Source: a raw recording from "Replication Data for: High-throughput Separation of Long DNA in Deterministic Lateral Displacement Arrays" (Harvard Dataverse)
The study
The authors drive purified, stained DNA of different lengths by pressure through PDMS micropillar arrays (deterministic lateral displacement, which shifts particles sideways according to size). They test how DNA length, concentration and flow speed affect its lateral position at the outlet. There are no cells or enzymes; transport is passive.

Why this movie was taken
It is one of many recordings at different pressures and concentrations, made to measure lateral DNA distributions. It shows phage lambda DNA (48.5 kbp) at the array outlet at a listed 200 mbar; speed is not listed. The concentration is uncertain: 6 µg/mL is inferred, but the unlisted file sits in the 117 µg/mL folder. Buffer is 5x TE with 3% beta-mercaptoethanol and Pluronic, at 22 °C. Sample enters along one side, next to DNA-free buffer; flow is inferred to run bottom to top. Grey is widefield fluorescence of YOYO-stained DNA; pillars are unstained (pitch about 18 µm, gaps 2.8 µm). 10x, 1.6 µm/pixel, 220 consecutive frames 101.7 ms apart, 18.82 to 41.10 s of a 60 s recording. The 100 ms exposure blurs moving DNA, and apparent pattern motion may be aliased. Contrast is fixed, gamma 0.7, with light smoothing. When flow started is unknown.

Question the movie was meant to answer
Where across the array width does the DNA leave at this pressure, and does that distribution stay the same or change over time?

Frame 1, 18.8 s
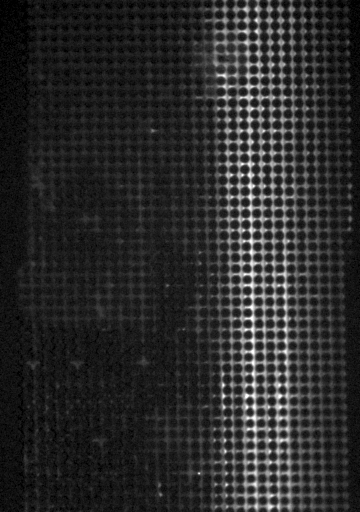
Long, flexible lambda DNA molecules are being carried by pressure-driven flow through a forest of micropillars. Each relaxed coil is roughly a micrometre across, smaller than the 2.8 µm gaps, and can be stretched and deformed by the flow. In deterministic lateral displacement, particles below a critical size zigzag with the mean flow, while larger ones are bumped sideways at each row. Coils have no fixed size: shear can elongate them, and near or above the overlap concentration (about 100 µg/mL for lambda DNA in 5x TE, from PMC10893274) neighbours interact and the solution becomes viscoelastic. The recording tests where DNA leaves the array and whether that position holds.

YOYO fluorescence shows most DNA already travelling in a band about seven pillar columns wide, well to one side of the array's midline. Dimmer DNA fills the columns between the band and the nearer side wall, while the opposite half is nearly DNA-free. The band is not uniform: upstream, assuming upward flow, two DNA-rich lanes flank a weaker core, and they even out downstream. A hazy disturbance at the band's inner edge, near the downstream end, is a built-in defect: a dark blockage joins neighbouring pillars there, and the same one appears in other recordings of this array. One exposure cannot show whether this distribution is steady, nor does brightness settle the uncertain concentration.

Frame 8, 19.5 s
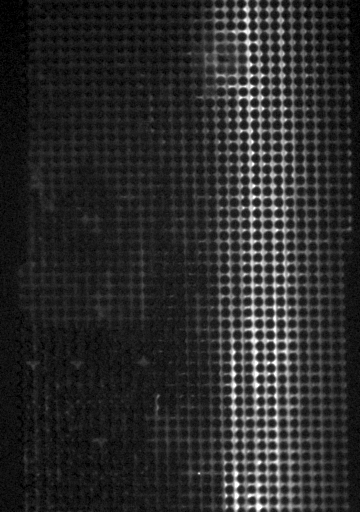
The DNA band is not steady from moment to moment: DNA-rich patches are travelling through it. From about 19.2 s a new patch enters upstream as three intense lanes separated by weaker columns, and its leading end advances two to three pillar rows per exposure, so by 19.5 s it reaches well into the upstream third. Its innermost lane runs about one column farther from the midline than the lane it replaces, yet the band as a whole stays in place.

Because single coils are smaller than the gaps, such grouping suggests molecules interacting, perhaps through elastic stresses from stretched chains. Uneven supply from upstream could also explain it.

In the DNA-poor half, an isolated bent strand, probably a stretched DNA molecule or aggregate, advances only about eight rows in the same direction, supporting the inferred flow direction. It rides close against the outer side of its lane, beside the pillars. A fainter, longer streak next to it covers six to seven rows per exposure, so DNA that stays clear of the pillars travels several times faster. The downstream hazy disturbance stays put, as a fixed obstruction should.

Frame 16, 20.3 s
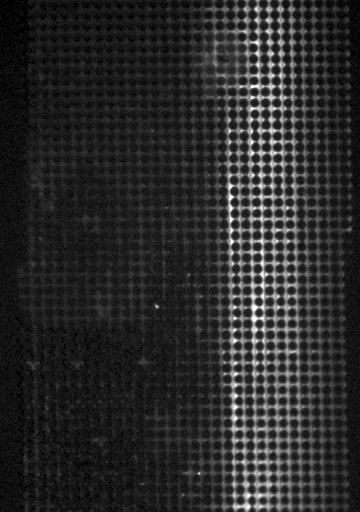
The DNA-rich patch is sweeping down the array, so the lateral profile depends on when and where it is sampled. The leading end of its innermost lane has advanced roughly 20 pillar rows in 0.8 s and nears the hazy disturbance. This lane lies about two columns closer to the midline than the bright lane that was ahead of it. Behind it, upstream DNA has become dimmer and more even, with the patch's outer lane fading first and a short bright segment now appearing at the upstream end. The band's overall limits barely change: DNA is redistributed within it.

The isolated strand covers only about nine rows, alternating between extended and compact. It stays against the outer side of its lane throughout, as expected of an object being bumped from pillar to pillar, and slows to less than one row per exposure by 20.2–20.3 s. From about 20.0 s a thin streak passes beside it at six to seven rows per exposure, so the strand's slowness comes from its place beside the pillars and does not report the speed of free DNA. The patch's front is itself slower than that streak. Elastic interactions between chains remain plausible, but pulsed supply from upstream is not excluded.

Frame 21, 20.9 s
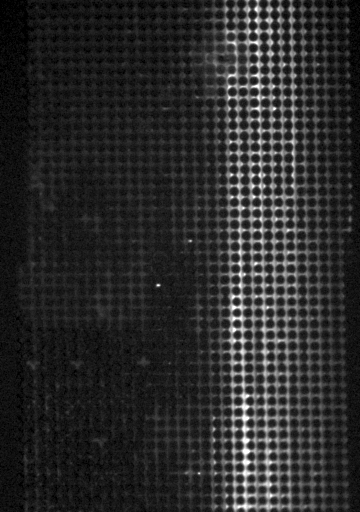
The DNA band is shifting slightly toward the array midline as new DNA-rich material passes, so its edge is not fixed. At the downstream end, the innermost lane has reached the hazy disturbance and continues beyond it, widening the dense band there by about one column. The lane breaks and bends sideways around the haze, as expected where a defect blocks the direct path. Upstream, the short bright segment has lengthened by about nine rows, and a weaker, beaded lane now runs two or three columns nearer the midline. Some DNA therefore enters farther over, whether through uneven supply or interactions between chains.

The isolated object advances only about two rows, and a second speck about three. The first alternates between a dot in a gap between rows and a curve spanning exactly one row, probably its path around a pillar blurred during exposure. By 20.9 s it has all but stopped and is slipping sideways through the space between two rows, away from the DNA-poor side. This looks like the start of a zigzag step, in which the mean flow carries an object off one pillar column toward the next.

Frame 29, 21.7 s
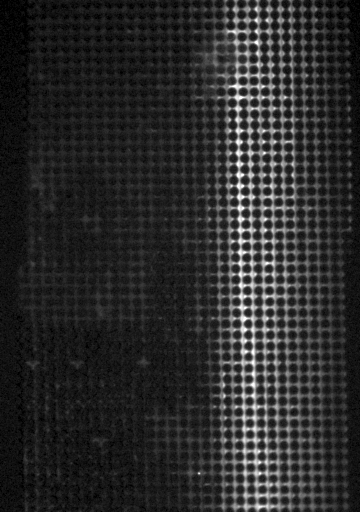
The DNA-rich segment that had entered upstream is now travelling through the array, so the inward shift in my last note was a passing fluctuation rather than steady drift. The beaded inner lane first extends downstream by about 11 rows in 0.4 s. It then weakens upstream, where the inner edge retreats about one column and the band becomes more even. The inward shift has meanwhile moved downstream with the segment: in the downstream half its lane becomes dominant, and short of the haze the densest DNA now lies about two columns nearer the midline than at 20.9 s.

The nearly stalled isolated object completes its sidestep. Between 20.9 and 21.1 s it moves most of half a column outward, then stretches into a streak three or four rows long and accelerates to about 4 to 5 rows per exposure in its new lane. This is a zigzag step: the object crawled while held against a pillar column, crossed to the next, and joined the faster flow away from the pillars. Slow and fast DNA can therefore be the same material at different stages, so speed alone need not mean a difference in viscosity. Another speck upstream stays fixed; a bright spot sits at the same place in another recording of this array, so it is stuck there for long periods.

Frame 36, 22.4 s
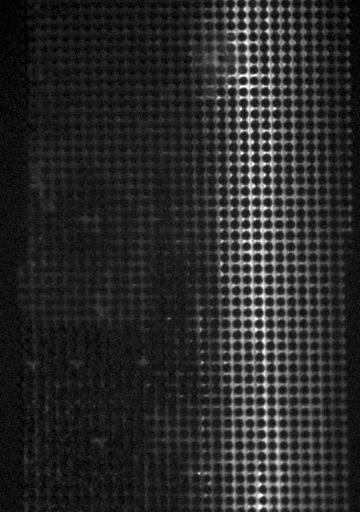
DNA is now shifting in opposite directions within the band, so its lateral profile is changing shape rather than drifting one way. In the upstream half, the densest lane now runs one to two columns farther from the midline. Meanwhile, a sparse, beaded lane enters at 21.9 s about two columns inside the previous inner lane, and its front covers about 12 rows in 0.4 s. The earlier beaded lane advances some 14 to 16 rows and fades behind its front.

The new lane supports repeated excursions at the inner edge. Its discontinuous beads suggest that DNA clusters arrive in bursts, through uneven supply or chain interactions. Its front moves about three rows per exposure, slightly faster than the older lane's. This would fit lower viscosity outside the dense core, but how closely each lane's DNA rides beside the pillars could also explain the difference.

Bright DNA bridges between columns persist beside the downstream haze, consistent with continued sideways diversion around an obstruction. The upstream speck stays fixed as the lane passes, which again fits material stuck to the array.

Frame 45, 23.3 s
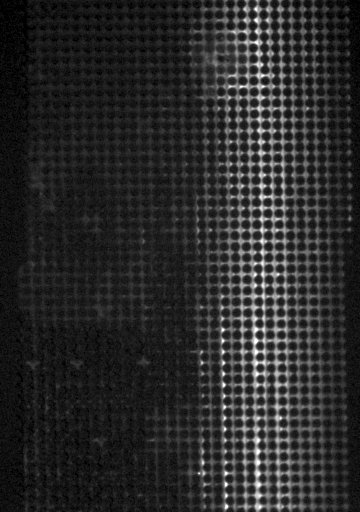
DNA has regrouped upstream into three intense lanes separated by weaker columns, resembling the 19.5 s patch, so this uneven profile recurs. The core lane enters first, at about 22.5 s. From 22.9 s a sharp lane follows at the dense band's inner edge, its front advancing about three rows per exposure. The outer limit barely moves. Downstream, the densest DNA now lies about one column farther from the midline, as the upstream outward shift is carried along.

Two columns inside the new lane, a sparse beaded lane also enters from about 22.6 s. A segment about five rows long breaks away ahead of it and advances about four rows per exposure; the match between its length and its travel suggests one bright molecule or aggregate smeared by motion. A lone speck in the nearly DNA-free half moves only about one row per exposure. It stays against the outer side of its lane and follows that lane, as DNA being bumped from pillar to pillar should.

At the downstream haze, a bright curl outlines one pillar at 23.0–23.1 s and then fades, consistent with DNA rounding or briefly catching on a pillar at the edge of the defect. The patterning still fits either chain interactions or uneven supply.

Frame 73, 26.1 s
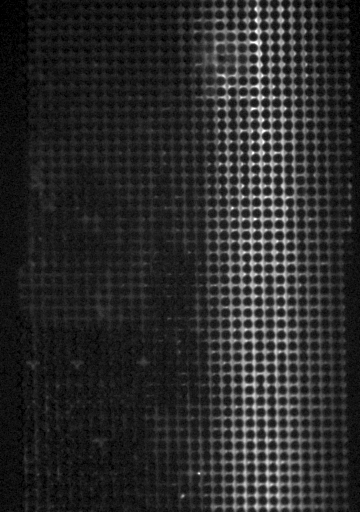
The DNA band is returning to a more even profile as the three-lane patch passes downstream, so the patterning comes in episodes. By 24.2 s the sharp inner lane reaches well into the downstream half while already fading upstream. At 24.7 s it is reduced to short beaded pieces in different columns, and the core lane outlasts it. By 26.1 s upstream DNA fills about six or seven columns with similar brightness, while a dominant core lane survives mainly near the downstream end.

This evenness appears first upstream, which suggests that a smoother profile is being carried in, not that DNA is spreading sideways throughout the array at once. The earlier patch also gave way to more even DNA, but two episodes do not establish a regular period. Either pulsed supply or intermittent chain interactions farther upstream would fit.

The inner edge loses its sparse outlying lane, whereas the outer limit barely moves. A bright speck beside it stays fixed throughout, probably trapped DNA, and bridges persist around the downstream haze.

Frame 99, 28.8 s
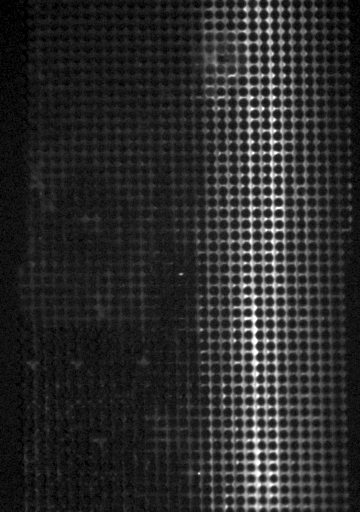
The DNA is regrouping into intense lanes for a third time, so the even profile at 26.1 s was only an interlude. A short beaded lane enters first along the inner edge at about 26.6 s, followed at 27.1 s by a bright core segment. By 28.4 s two dense core lanes flank a weaker column over much of the array, and the lower-contrast DNA ahead of them has been carried downstream. By 28.8 s one dominant lane has formed in the upstream half between the two earlier lane positions.

A second beaded lane arrives at 27.9 s, one column nearer the midline, moving that edge inward while the outer limit barely changes. Core onsets near 19.2, 22.5 and 27.1 s are unevenly spaced, arguing against a strictly regular pulse in supply. Irregular supply or chain interactions remain possible.

In the nearly DNA-free half, an object takes a complete zigzag step. It creeps about five rows from 27.3 to 27.7 s against the outer side of its lane, slips sideways between two pillars at 27.7–27.8 s, and then accelerates in the next lane as a long streak covering five to seven rows per exposure. Pillar contact slowed it; crossing to the next column freed it. The trapped speck beside the band stays fixed.

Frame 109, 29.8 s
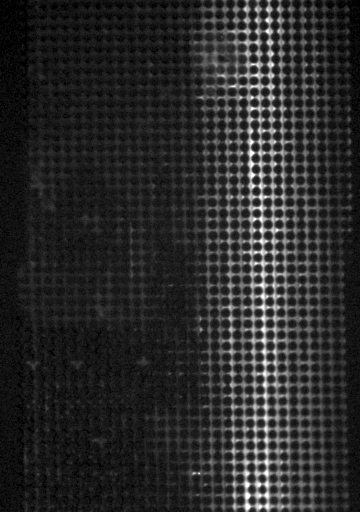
The DNA band is shifting outward again, by about one column. The dominant inner core lane is carried into the downstream half, while upstream its neighbour, one column farther from the midline, takes over. The upstream inner edge dims, and its beaded pieces move away downstream at about two rows per exposure. By 29.8 s another bright core segment enters one to two columns nearer the midline, starting a fourth episode before the third has cleared. The pattern therefore remains irregular, which still fits either uneven supply or chain interactions.

In the nearly DNA-free half, one streak about five rows long covers some 18 rows from 29.5 to 29.8 s, roughly six per exposure, with its blur nearly matching its travel. It runs near the middle of its lane, clear of the pillars. The core lane's trailing end recedes at about three to four rows per exposure, only about half as fast. Dense DNA may flow more slowly because it is more viscous, but DNA riding closer to the pillars would also be slow. The trapped speck stays in place, intermittently appearing double, perhaps as passing DNA catches beside it.

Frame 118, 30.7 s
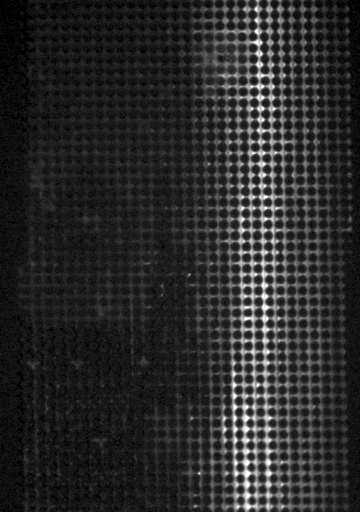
The fourth episode is developing in two steps, and DNA is shifting inward upstream while the downstream core shifts outward. The bright segment that entered at 29.8 s becomes a multilane patch, its inner front advancing about two to three rows per exposure. From 30.4 s a sharper lane enters about one column nearer the midline, followed by a beaded lane a further column in. The sharper lane's front covers about three rows per exposure. Downstream, the densest DNA moves outward by about one column. The band's outer limit barely changes.

In the nearly DNA-free half, a second streak, five to seven rows long, follows the same column as the one at 29.8 s and travels about seven rows in one exposure. Its blur matches its travel, supporting fast transport outside the band. The contrast would fit a more viscous core, but lanes made of DNA riding close to the pillars would lag in the same way. Nearby, a bright object advances only about one row per exposure and becomes curved, probably DNA slowed while rounding pillars.

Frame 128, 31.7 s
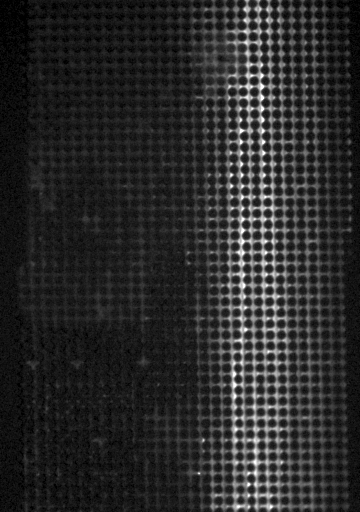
The fourth DNA-rich episode is moving toward the outlet while a more even profile follows it in. By 31.7 s the patch's inner lanes reach the haze, so the dense DNA near the outlet has widened inward by about one column from the single dominant lane at 30.7 s. Upstream, the two intense core lanes fade, leaving five or six columns of similar brightness. The outer limit barely changes.

This evenness is brief: at 31.4–31.5 s a short, sharp lane enters at the dense band's inner edge and is carried downstream, its tail already leaving by 31.7 s. Such short bursts fit irregular supply or chain interactions upstream.

An isolated bead just inside the band covers about 14 rows in 1 s, whereas the sharper beaded lane advances roughly two to three rows per exposure. This bead is probably DNA slowed by pillar contact, so position outside the dense core does not by itself guarantee fast transport. The trapped speck remains fixed.

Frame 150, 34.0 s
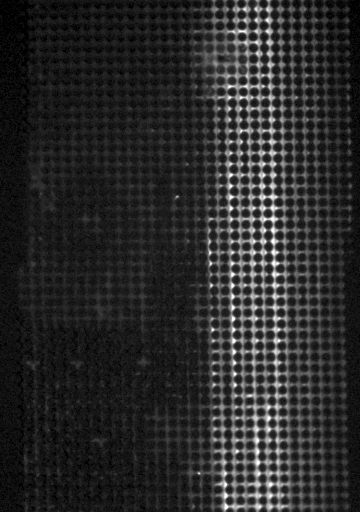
DNA is entering upstream in a fifth lane-rich episode, this time extending the dense band farther toward the midline. A short inner lane passes at 32.1 s and the profile evens out by 32.5 s. By 33.3 s several intense lanes have formed, with a sharp new one at the inner edge about two columns inside the upstream edge lane at 31.7 s.

The new lane's front covers about 16 rows by 34.0 s, roughly two per exposure, while its upstream part dims. Near the outlet, the inner shoulder fills by about one column and bridges around the haze, while the outer limit barely changes. Lambda DNA typically diffuses only a micrometre or two in this time, far less than one pitch, so diffusion cannot explain these shifts. Flow must deliver or divert DNA sideways, through uneven supply or chain interactions.

A faint streak at 33.6 s can be followed in the same column as it slows from about four rows per exposure to barely one and becomes a bright comma-shaped object by 34.0 s. As it slows, it drifts from the middle of its lane toward the pillars on the outer side. It is therefore one molecule or aggregate, slowed as it comes up against a pillar.

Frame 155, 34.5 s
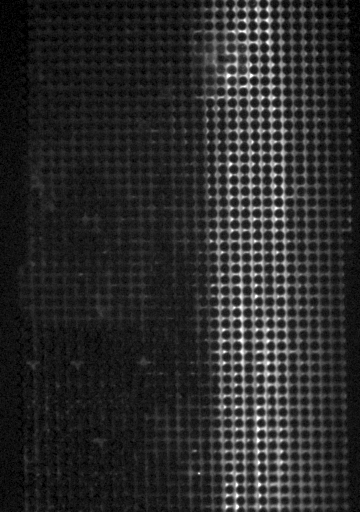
The fifth DNA-rich episode is passing downstream, and the DNA now entering behind it lies slightly farther from the midline. Upstream, the dense band's inner edge retreats by about half a column. A sharp lane enters there from 34.1 s, just outside the old edge lane, and its front covers three to four rows per exposure. By 34.5 s it has blended into a broad profile of about six columns of more similar brightness. The old edge lane's front moves on at two to three rows per exposure, breaking into beads as it nears the haze, where bright bridges strengthen. The outer limit hardly moves, so the earlier inward excursion was again temporary.

The comma-shaped object holds its row at 34.1 s but shifts sideways, outward by about a fifth of a column, and is gone by 34.2 s. DNA was probably pausing at a pillar before stepping across toward the next column. Beside the fixed trapped speck, a bead appears at 34.2 s and climbs two rows by 34.4 s, then stalls. At least some of the speck's doubling is therefore probably slow DNA passing it.

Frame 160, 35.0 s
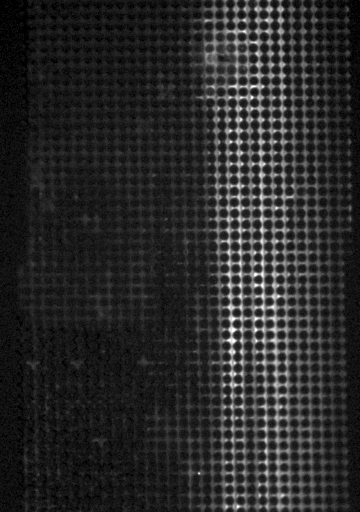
Another short burst of DNA is entering as the fifth episode clears, so the broad profile at 34.5 s has already become uneven again. From about 34.6 s an intense lane rises roughly two columns closer to the midline than the core lane, its front advancing about three rows per exposure. Its tail has left the upstream end by 35.0 s, moving at the same rate, making it a compact DNA-rich segment rather than a lasting path. The DNA behind it forms two moderate lanes flanking a weaker core, like the opening frame. Irregular supply or chain interactions farther upstream still fit.

Farther downstream, the band's inner edge retreats only slightly as the old beaded edge lane is carried away, so the outward shift seen upstream at 34.5 s is just beginning to reach the outlet. The outer limit hardly moves, and bridges persist around the haze.

The stalled bead beside the trapped speck disappears after 34.6 s while the speck stays, supporting slow DNA passing it.

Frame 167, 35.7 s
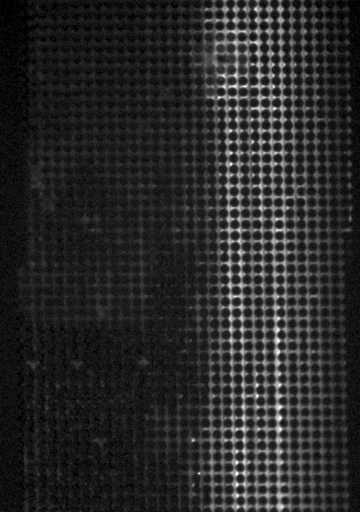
DNA is becoming denser on the outer side of the band's core while a dim shoulder spreads toward the midline, so the profile is broadening upstream rather than shifting one way. The compact segment seen at 35.0 s is carried downstream and loses contrast. From about 35.2 s a sharp lane enters some four columns farther from the midline, its front advancing just over two rows per exposure. At the upstream end, the inner core lanes move outward by about one column, yet the dimmer column inside them brightens. A short, bright segment between these lanes moves at a similar two to three rows per exposure. The outer limit hardly changes. Neighbouring lanes therefore strengthen independently, which a simple rise and fall in total DNA supply would not explain; uneven lateral supply or local chain interactions would.

Several beads pass on either side of the trapped speck, advancing a row or so and pausing. They are probably DNA repeatedly slowed by pillars there, while the speck stays fixed.

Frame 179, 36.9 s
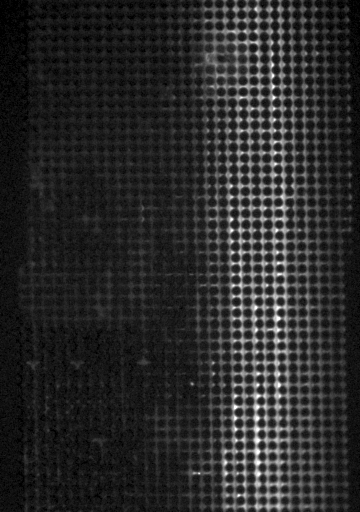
DNA is refilling the weak core between the two lanes seen at 35.7 s, making the upstream band three-laned again. A sharp lane strengthens along the dense band's inner edge by 36.3 s. As it moves on, a core lane enters two columns farther from the midline, its front covering about 15 rows by 36.9 s. Another short lane then enters one column closer to the midline than the sharp lane. This staggered filling again suggests uneven lateral supply or local chain interactions rather than one uniform pulse.

Meanwhile, the outer lane's front approaches the haze at roughly two rows per exposure, much as it entered. It keeps to the outer side of its lane, close to the pillars, which would help explain why it is slow. Near the outlet, the inner lane fades while this outer one holds, so the densest DNA shifts outward and the bridges around the haze weaken, while the band's outer limit hardly changes.

Inside the band's edge, a bead climbs about two rows in 0.6 s, consistent with DNA slowed by pillar contact. The trapped speck stays fixed.

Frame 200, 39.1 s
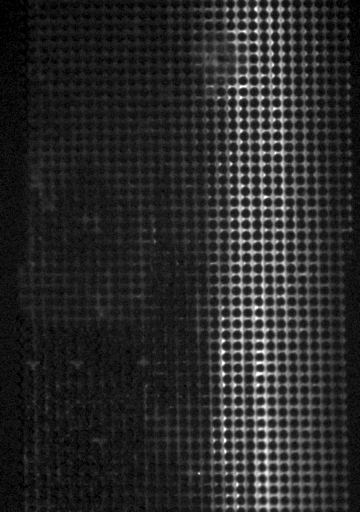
DNA has passed through another brief even interlude and is now entering as intense lanes again, with the new edge lane nearer the midline. The three lanes seen at 36.9 s move downstream and lose contrast. By 37.9 s, upstream DNA fills about five or six columns with similar brightness. From 38.4 s a core lane strengthens. A beaded lane grows along the inner edge from 38.6 s, its front advancing about 14 rows by 39.1 s, or nearly three per exposure. A shorter lane follows one column farther in.

Near the outlet, the dense band instead narrows from its inner side by one to two columns and becomes brighter and more laned, while bridges persist just upstream of the haze. The outer limit hardly changes. Upstream and outlet profiles are again out of step, as expected if irregular supply or chain interactions create patterns that are then carried downstream.

In the DNA-poor half, an object at a standstill at 38.0–38.1 s slips sideways between two rows of pillars, then streaks along the next lane at six to seven rows per exposure: another zigzag step. Later, a paired speck advances about four rows in 0.3 s, slowed beside the pillars. The trapped speck stays fixed and looks single again.

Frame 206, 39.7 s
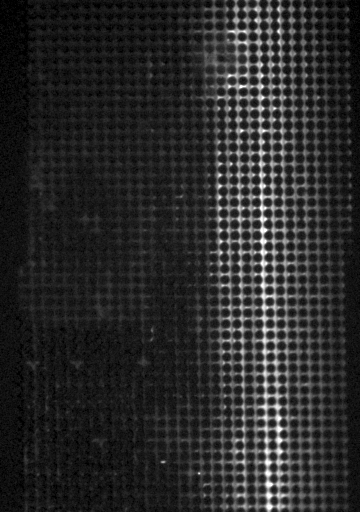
DNA is concentrating into the core upstream while the inner edge empties, so the inward shift at 39.1 s was another temporary excursion. The inner-edge lane proves to be a compact DNA-rich segment: its front and tail both move about 15 rows downstream in 0.6 s, roughly 2.5 per exposure. The core lane lengthens behind it into a nearly continuous dominant lane, and from 39.5–39.6 s another lane enters one column farther from the midline. The outer limit hardly moves. Neighbouring lanes again strengthen at different times, which still fits uneven lateral supply or chain interactions.

In the DNA-poor half, the paired speck speeds up and also covers about 15 rows, still close to the pillars on the outer side of its lane. Nearby, another object advances only about three rows in 0.5 s, switching between curve and dot. From 39.6 s it moves sideways between two rows, starting a zigzag step toward the next column. The trapped speck stays fixed.

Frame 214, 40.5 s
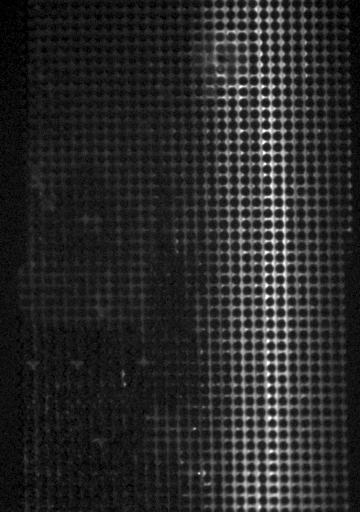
DNA is shifting outward along the middle of the array while a more even profile enters behind, so the dominant core lane at 39.7 s was transient. At mid-array, the lane that entered beside it moves downstream. By 40.5 s, the densest DNA occupies the two columns just outside the old core. The inner-edge lane fades as its tail moves downstream, pulling that edge back about one column. Upstream, DNA spreads over about five columns of more similar brightness. The old core lane survives mainly near the outlet, and the outer limit hardly moves. The outlet profile therefore still lags the upstream one, which fits irregular supply or chain interactions farther up.

As the inner-edge segment reaches the haze, DNA runs round the midline side of the defect from about 39.8 s and outlines a pillar just upstream of it at 40.4–40.5 s, so the brightening there is mainly diverted DNA passing through. In the DNA-poor half, the sidestepping object completes its step and accelerates away as a streak, while a curved object advances about 11 rows in 0.7 s along the outer side of its lane, slowed beside the pillars. The trapped speck stays fixed, again with a bead beside it.

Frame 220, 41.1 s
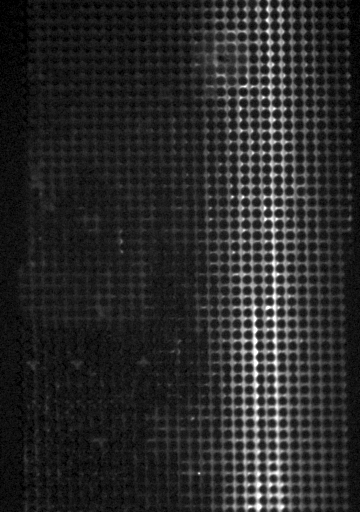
DNA has regrouped upstream into two intense lanes flanking a weaker column, so the even profile at 40.5 s was only another brief interlude. The outer lane strengthens from about 40.7 s, as the inner one enters two columns closer to the midline; the inner front covers about 17 rows by 41.1 s, roughly four per exposure. Near the outlet, the densest DNA instead moves outward by about one column, as the mid-array shift is carried downstream.

The outline at the haze fades as the tail of the inner-edge segment passes, consistent with DNA diverted round the defect. The bead beside the trapped speck also leaves while the speck stays. The curved object in the DNA-poor half covers about 12 rows without leaving its column or its place beside the pillars, as DNA in bumping mode should.

Over these 22 s, DNA stays in one off-centre band with a nearly fixed outer limit, but its internal profile and inner edge never settle. Irregular supply and upstream chain interactions remain unresolved.

